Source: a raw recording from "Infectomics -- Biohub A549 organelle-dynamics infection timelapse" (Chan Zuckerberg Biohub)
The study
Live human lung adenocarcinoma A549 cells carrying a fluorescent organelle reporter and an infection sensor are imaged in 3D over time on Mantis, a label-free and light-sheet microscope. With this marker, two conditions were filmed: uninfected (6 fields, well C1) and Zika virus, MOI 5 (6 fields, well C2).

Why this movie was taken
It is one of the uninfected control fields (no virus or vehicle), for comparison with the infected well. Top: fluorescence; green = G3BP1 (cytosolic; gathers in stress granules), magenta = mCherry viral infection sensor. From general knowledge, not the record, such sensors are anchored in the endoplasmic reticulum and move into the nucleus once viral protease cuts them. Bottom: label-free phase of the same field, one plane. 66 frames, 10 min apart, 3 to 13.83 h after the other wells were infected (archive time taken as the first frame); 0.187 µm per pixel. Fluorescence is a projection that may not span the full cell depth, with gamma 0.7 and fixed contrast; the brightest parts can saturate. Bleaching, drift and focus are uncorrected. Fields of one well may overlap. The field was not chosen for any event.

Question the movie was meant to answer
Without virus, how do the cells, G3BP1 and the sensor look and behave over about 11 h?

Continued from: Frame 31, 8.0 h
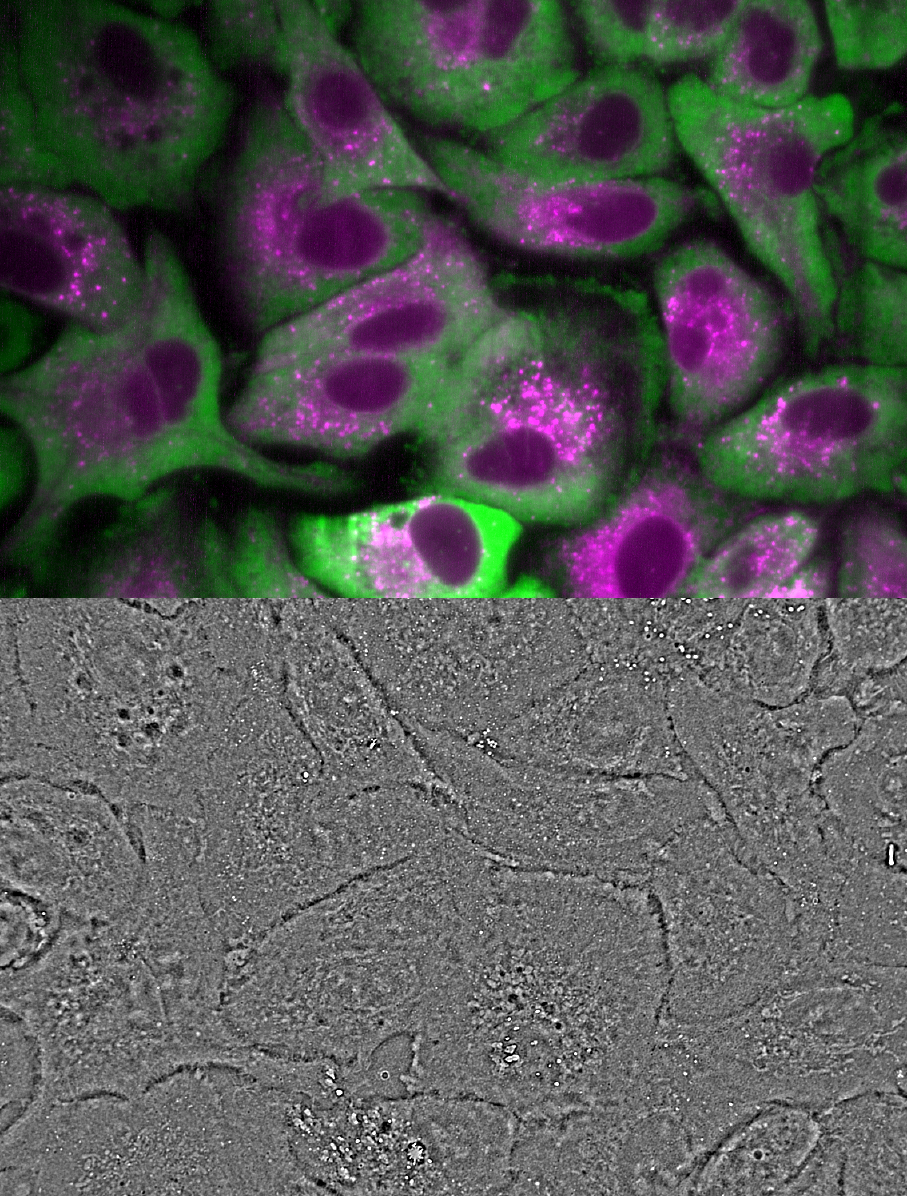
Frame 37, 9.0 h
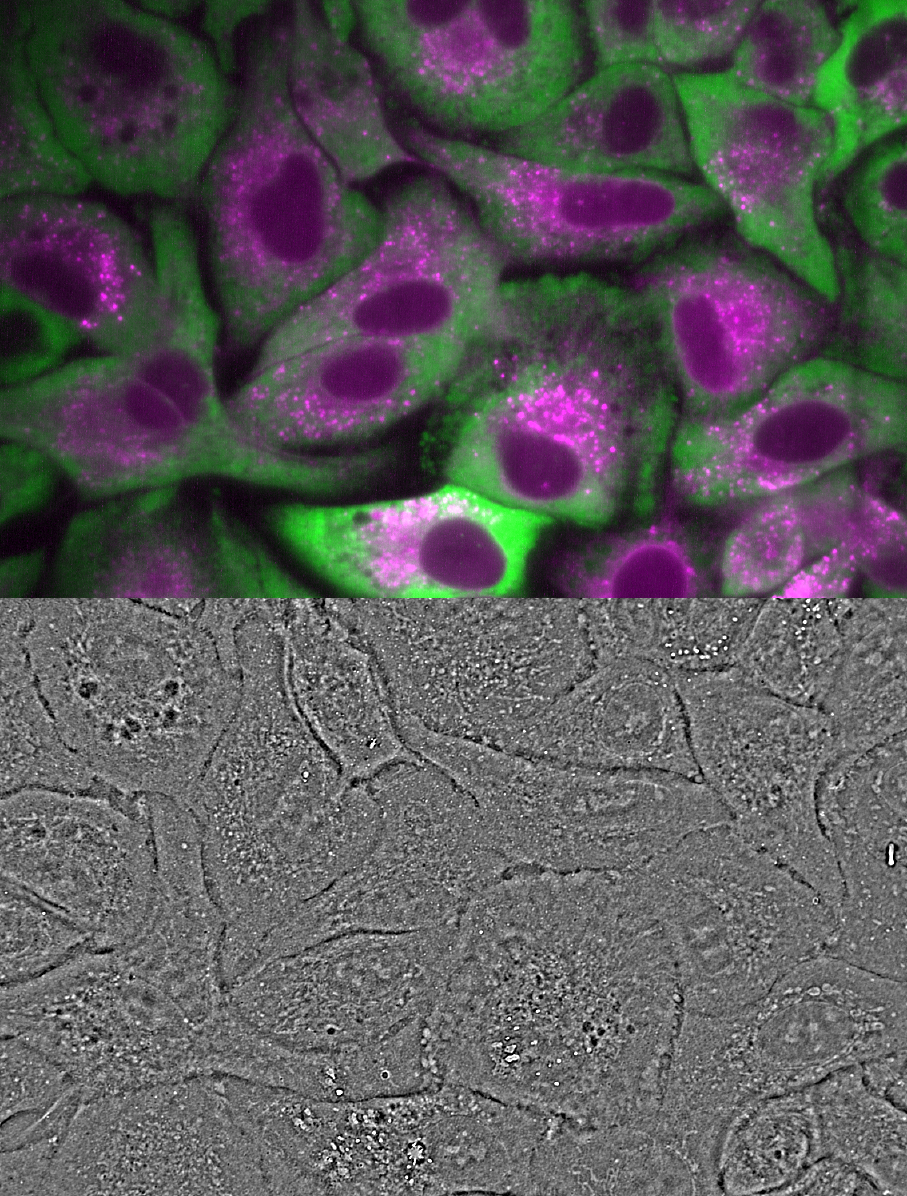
The nucleus that folded and recovered earlier, in the cell above the central pair, folds again. A shallow notch, present since about 7.8 h, becomes a deep cleft by 8.3 h as the upper neighbour's G3BP1-filled tip presses in. The nucleus curls around that tip at 8.5–8.7 h, then passes to the other side and is an elongated, nearly smooth body by 9.0 h. This repetition at the same contact strengthens the mechanical-obstacle explanation: the nucleus is probably being dragged around its neighbour as the cell repolarises. Nuclear sensor stays confined, with no sign of rupture.

That neighbour narrows sharply by 9.0 h and its dark nuclear outline fades after 8.8 h, suggesting envelope breakdown at mitotic entry, although a focus shift remains possible.

The lower daughter's nuclear lobes merge into one smooth, elongated nucleus by 8.8–9.0 h, with the puncta now alongside it. Its lobes were therefore a temporary post-mitotic shape, probably smoothed as the nucleus expanded. The large upper-left cell now holds several phase-dark round bodies that exclude both reporters, probably vacuoles. The thin central cell keeps a ruffled, G3BP1-containing margin. G3BP1 elsewhere forms no clear granules.

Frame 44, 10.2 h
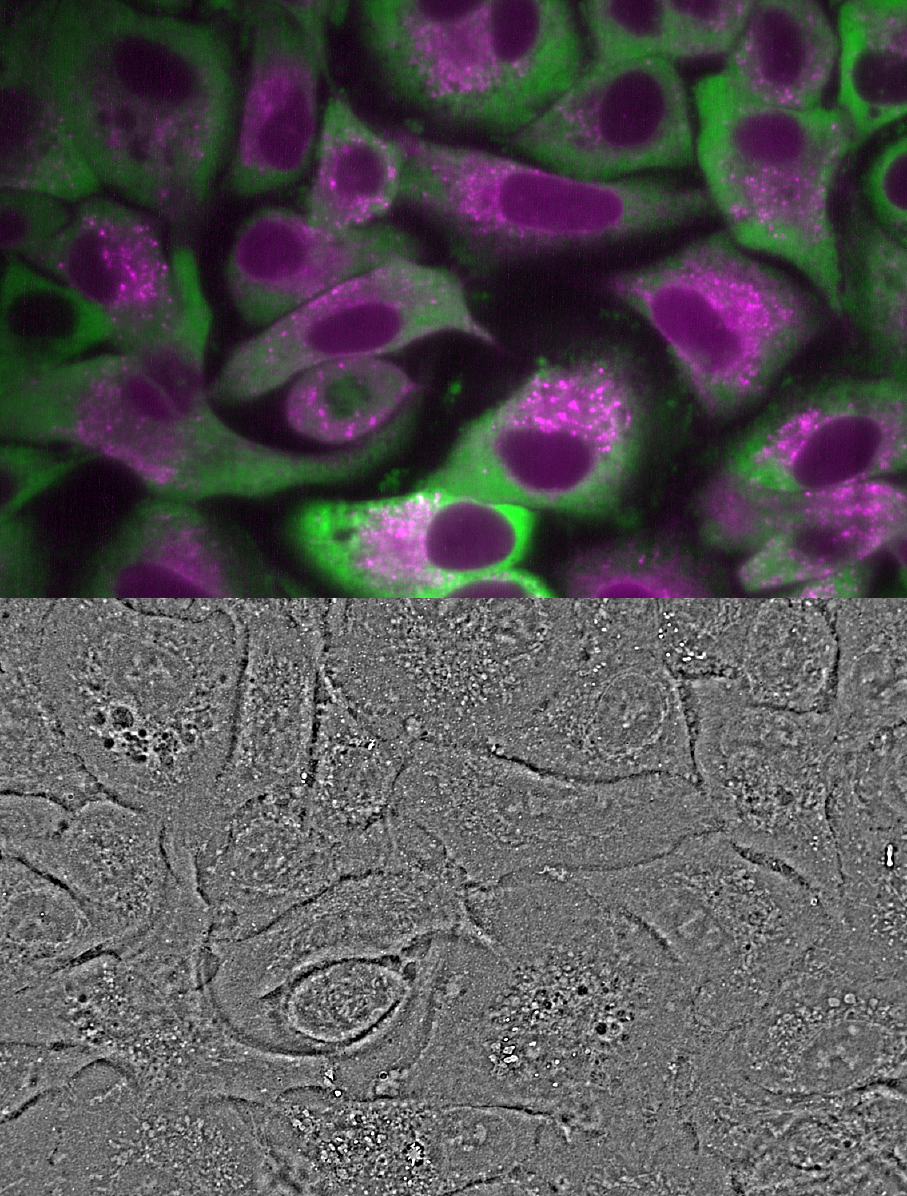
A wave of divisions passes through the upper and central cells. The narrow upper neighbour does divide, appearing as two rounded daughters by 9.2 h, so its fading nucleus was mitotic entry rather than a focus shift. The left cell with bright sensor puncta rounds and loses its nuclear outline at 9.3 h and is two small round daughters at 9.5 h, each with a share of the puncta.

The cell whose nucleus folded twice divides as well. Its nucleus is intact at 9.7 h, the cell is round with puncta ringing the centre at 9.8 h, and two daughters separate by 10.0 h. Repeated nuclear deformation therefore did not keep this cell out of mitosis.

The lower cell of the central pair rounds up alone at 10.2 h with G3BP1 filling its former nucleus, while the upper one stays spread with its nucleus intact. Their separate timing fits two cells, because nuclei sharing cytoplasm usually enter mitosis together.

The thin central cell's G3BP1-containing margin fades, but G3BP1 signal dips across the whole field by 10.2 h and phase still shows a lamella-like edge, so a shift in imaged depth explains this better than retraction. No clear stress granules accompany these divisions.

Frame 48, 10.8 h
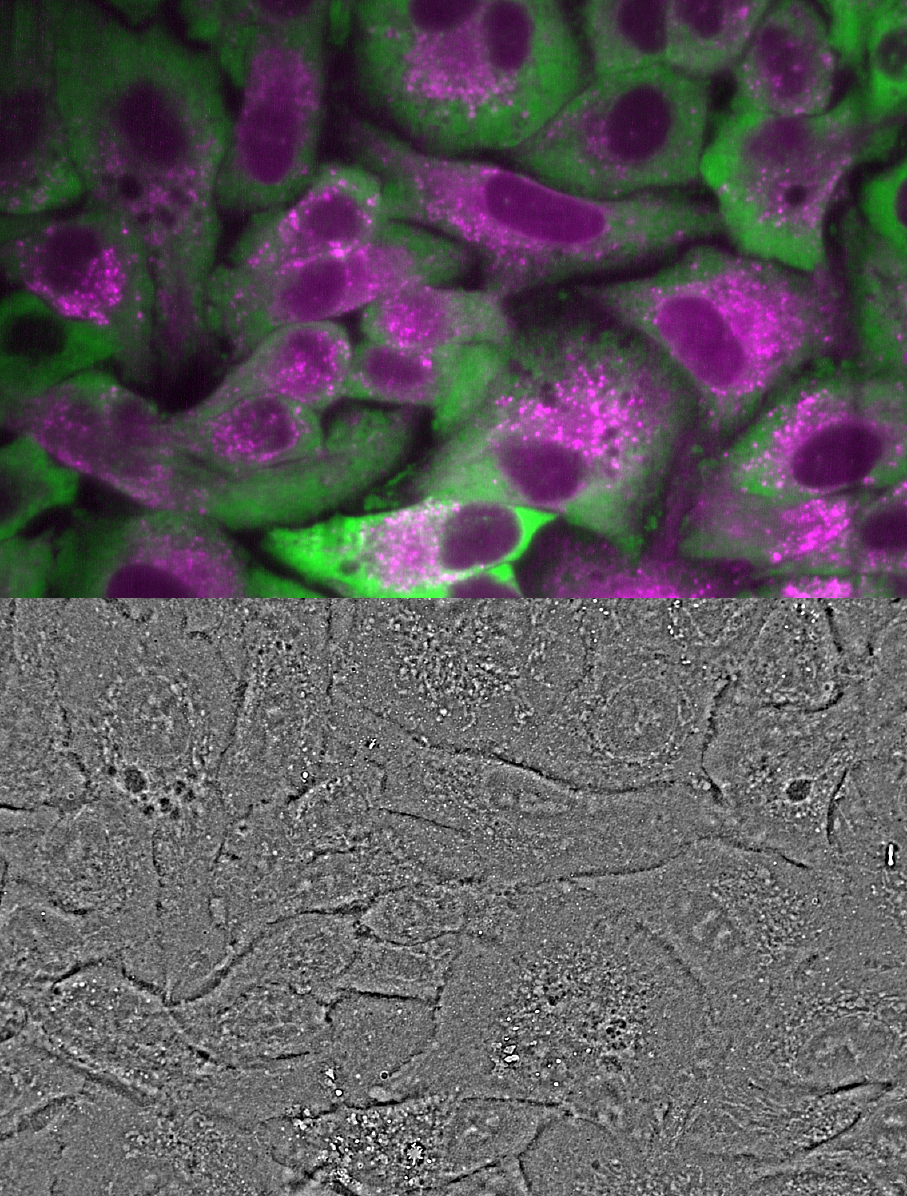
Both central cells divide in sequence, leaving four daughters. The lower one has split by 10.3 h, just as the upper cell's nuclear envelope has broken down and G3BP1 fills the former nucleus around dark streaks, probably chromosomes. By 10.5 h the upper cell is two round daughters, while the lower pair is already respreading. Division within about 20 minutes of each other, together with their mirror-image start, suggests the two parents were sisters, though their birth was not filmed. All four daughters inherit sensor puncta, and their rebuilt nuclei increasingly exclude G3BP1; no clear stress granules form.

The thin central cell's G3BP1-containing margin is visible again, so its fading at 10.2 h was not retraction. Its sensor puncta scatter more widely around the nucleus, among small phase-dark bodies.

In an upper-right cell, a round, phase-dark body that excludes both reporters appears from about 10.3 h and enlarges to roughly 4 µm, probably a vacuole or large endosome. Organelle remodelling thus occurs without virus too.

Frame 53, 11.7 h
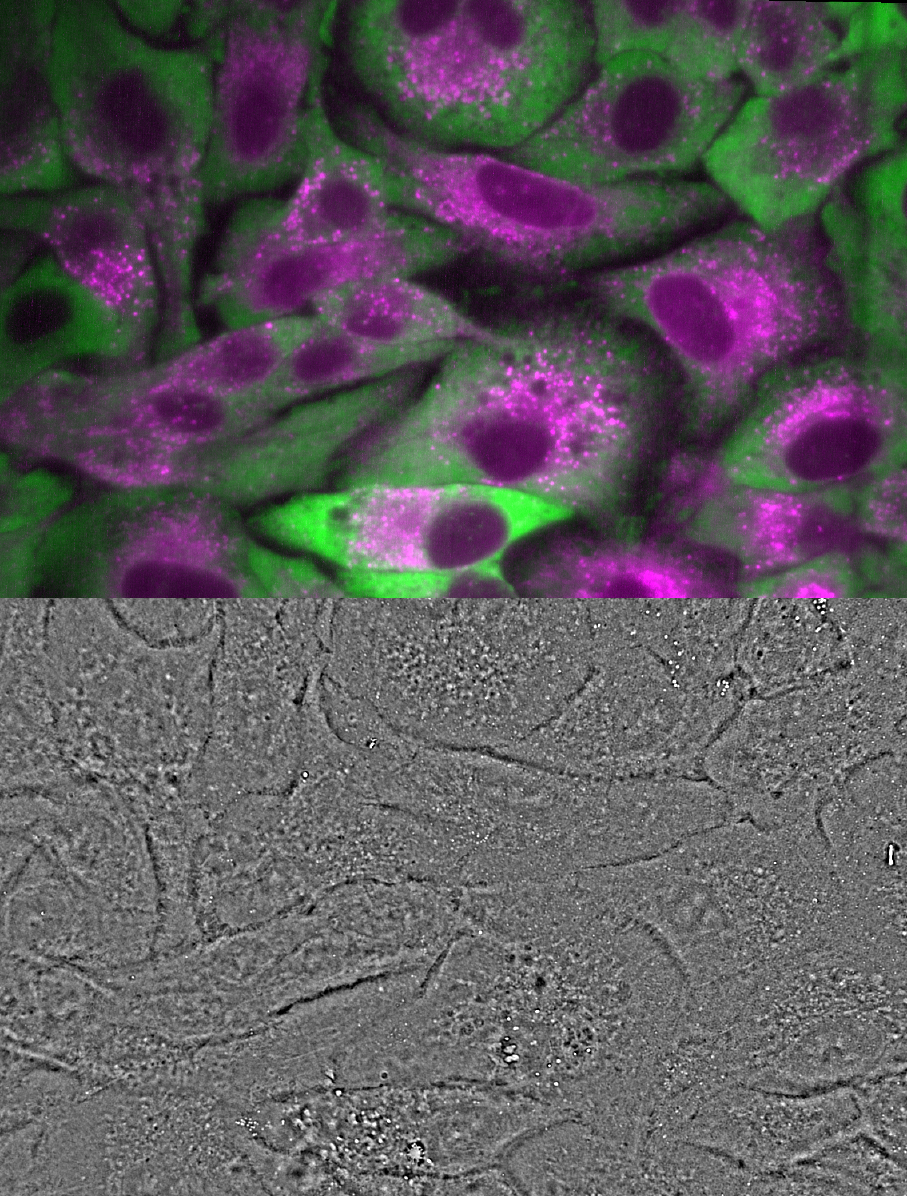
The four daughters of the central divisions finish re-entering interphase, flattening and elongating side by side. Their small nuclei become ovals that exclude G3BP1 cleanly, and the pair at the left lengthens along the lower neighbour as one long, shared-looking front in phase. The rightmost daughter's broad edge narrows by 11.3 h into a thin process reaching toward the thin central cell. Renewed adhesion and microtubule-guided polarity probably drive this. All four keep sensor puncta and dim nuclei, so mitotic mixing of the sensor leaves no visible lasting nuclear gain.

In the upper-right cell the round body that excluded both reporters does not persist. It distorts in phase at 11.3 h, lies nearer the cell margin at 11.5 h and is gone from both channels by 11.7 h. Fusion with the plasma membrane or collapse of a fluid-filled vacuole would explain this, but movement out of the imaged depth is possible. No clear stress granules form.

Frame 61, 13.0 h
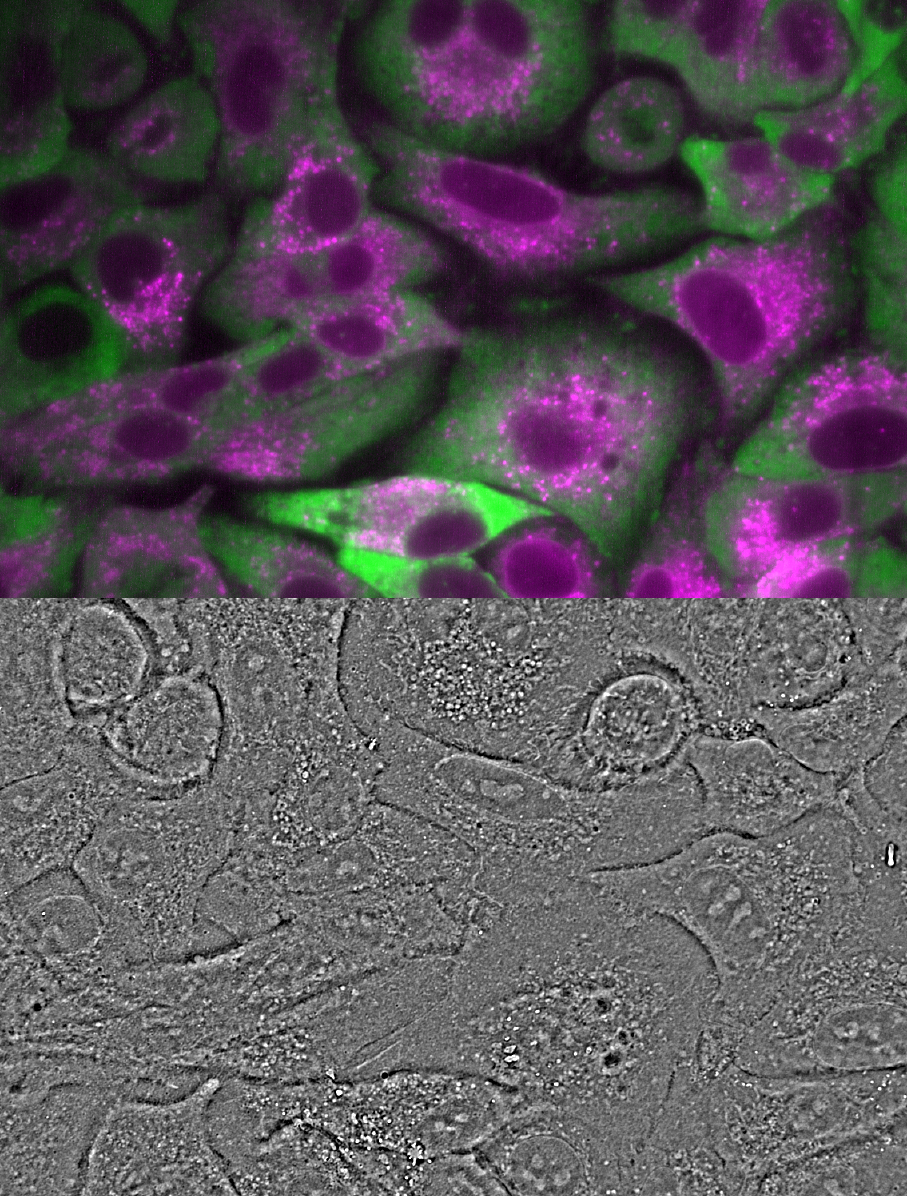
Another group of cells divides, so proliferation continues late in the uninfected culture. The strongly G3BP1-expressing cell at the upper right is spread at 11.8 h, has a ring of puncta around its former nucleus at 12.0 h and is two small daughters by 12.2 h; both respread, with nuclei excluding G3BP1 by 13.0 h. A small cell above it rounds without a nuclear outline at 12.2 h and shows a rebuilt nucleus soon after, so it probably divides too. The cell at the lower edge rounds around a dark centre at 11.8 h, probably its chromosomes, and two separated daughters replace it. The vacuole-bearing upper-left cell keeps a clear nucleus until 12.7 h, is round without one by 12.8 h and is two round cells at 13.0 h. To the right of the multinucleate cell, a neighbour has an intact nucleus at 12.8 h but is round at 13.0 h, with G3BP1 in its former nucleus and puncta around it, indicating mitotic entry. A cell at the lower-left edge enters mitosis at the same time.

The thin central cell carries round, phase-dark bodies that exclude both reporters beside its nucleus, the largest usually two, probably vacuoles or swollen endosomes. Its blurred nuclear edge could reflect overlying puncta or focus.

No clear G3BP1 granules or lasting nuclear sensor gain accompany any of this.

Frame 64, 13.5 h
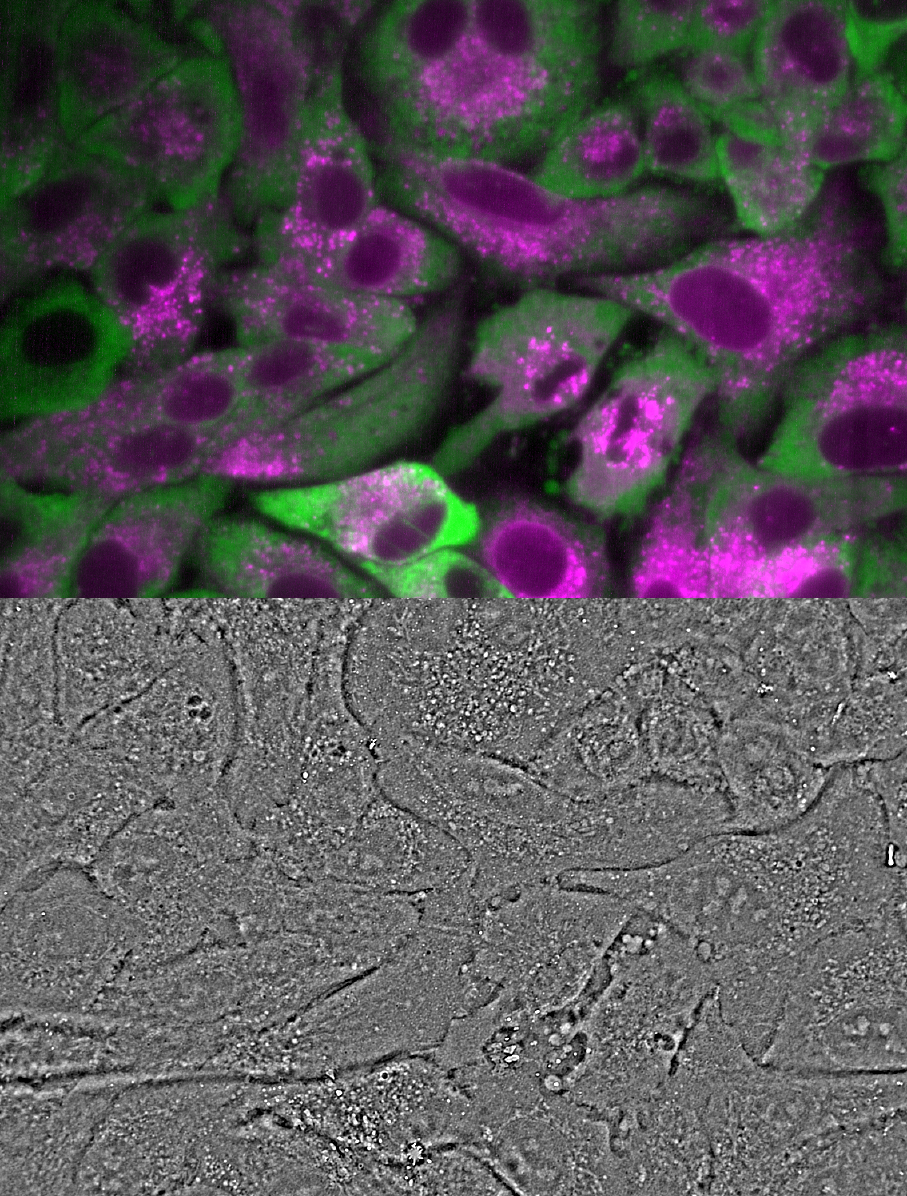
The thin central cell divides, so even this very flat, vacuole-bearing cell was healthy enough to cycle. Its nucleus is still clearly outlined at 13.2 h, so the blurred edge at 13.0 h was not envelope breakdown. By 13.3 h it has contracted into a dome on radial retraction fibres, and G3BP1 fills the former nucleus around dark masses, probably chromosomes. By 13.5 h two daughters are respreading, each with a compact dark body that is probably still-condensed chromatin. Their sensor puncta lay to one side before the split, and the right daughter now holds two to three times the punctate signal, suggesting unequal lysosome inheritance. Small G3BP1-containing bodies left between them are probably pinched-off cytoplasm.

The mitotic cell beside the multinucleate cell has become two daughters by 13.2 h, with G3BP1-excluding nuclei by 13.5 h, and the rounded upper-left pair flattens. The lower-left edge cell, mitotic at 13.0 h, is two small cells with condensed dark bars at 13.2 h and rebuilt nuclei at 13.3 h. The strongly G3BP1-expressing lower cell's nucleus gains a thin crease, probably an envelope fold. Clear stress granules remain absent, and interphase nuclei keep their dim sensor signal.

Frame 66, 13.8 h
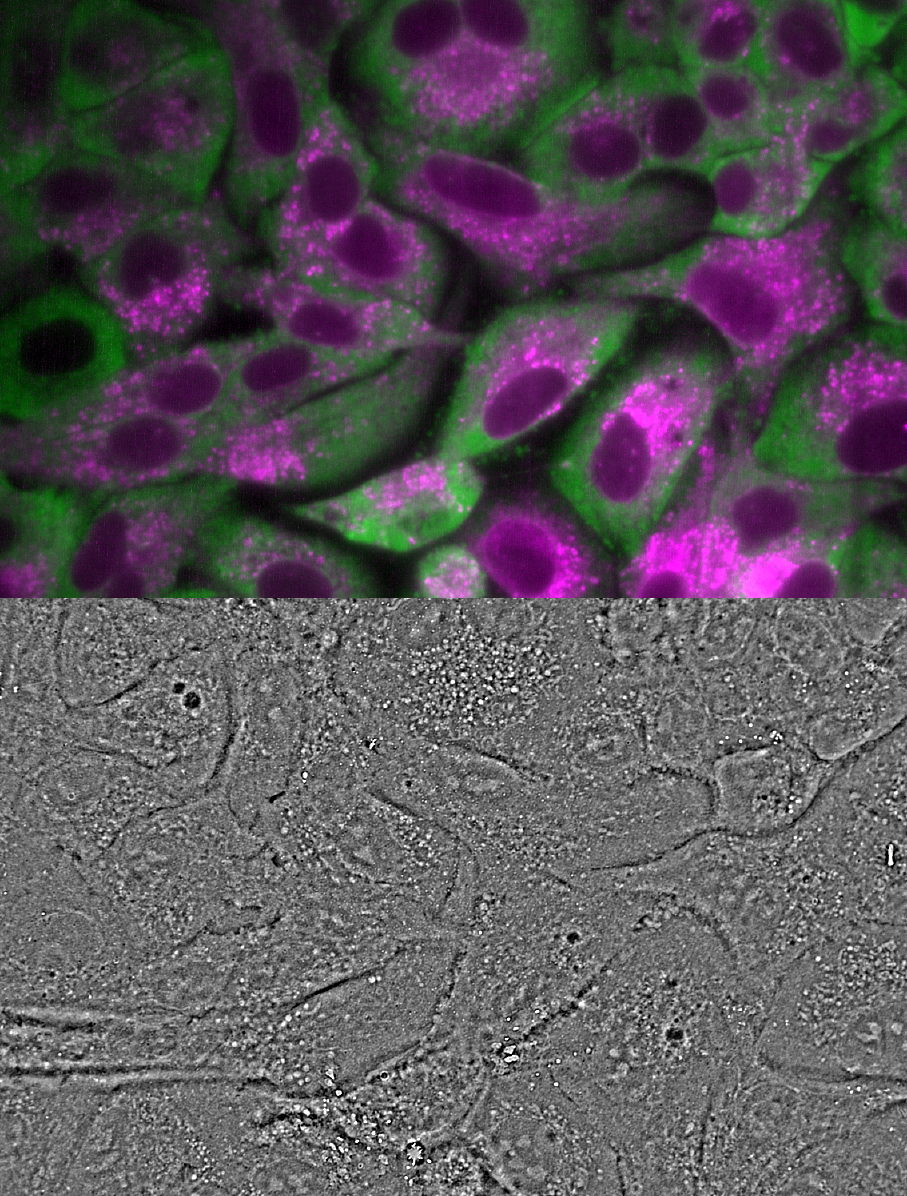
Both daughters of the thin central cell return to interphase. Their compact chromatin becomes oval nuclei by 13.7 h, and by 13.8 h these are larger and smooth, excluding G3BP1 cleanly, as expected once new envelopes and nuclear transport expand them. Sensor puncta over the right nucleus mostly clear to one side, and it keeps the brighter share. Phase-dark round bodies appear in both daughters, so the vacuoles were probably inherited.

The strongly G3BP1-expressing lower cell probably enters mitosis. Between 13.7 and 13.8 h it loses its nuclear outline, reporter signal crosses the former nucleus and its cytosolic G3BP1 dims as in other dividing cells here. A small neighbour below, also strongly expressing, is round and equally mixed, while the nucleus directly beside them stays sharp, which argues against a shift in imaged depth. The earlier crease may have been a prophase fold. If this cell was born at about 4.5 h, a cycle near 9 h would be unusually short for A549, so one of the two mitoses could be misread.

The uninfected baseline thus ends with cells still moving and dividing, without persistent stress granules or lasting nuclear sensor gain.

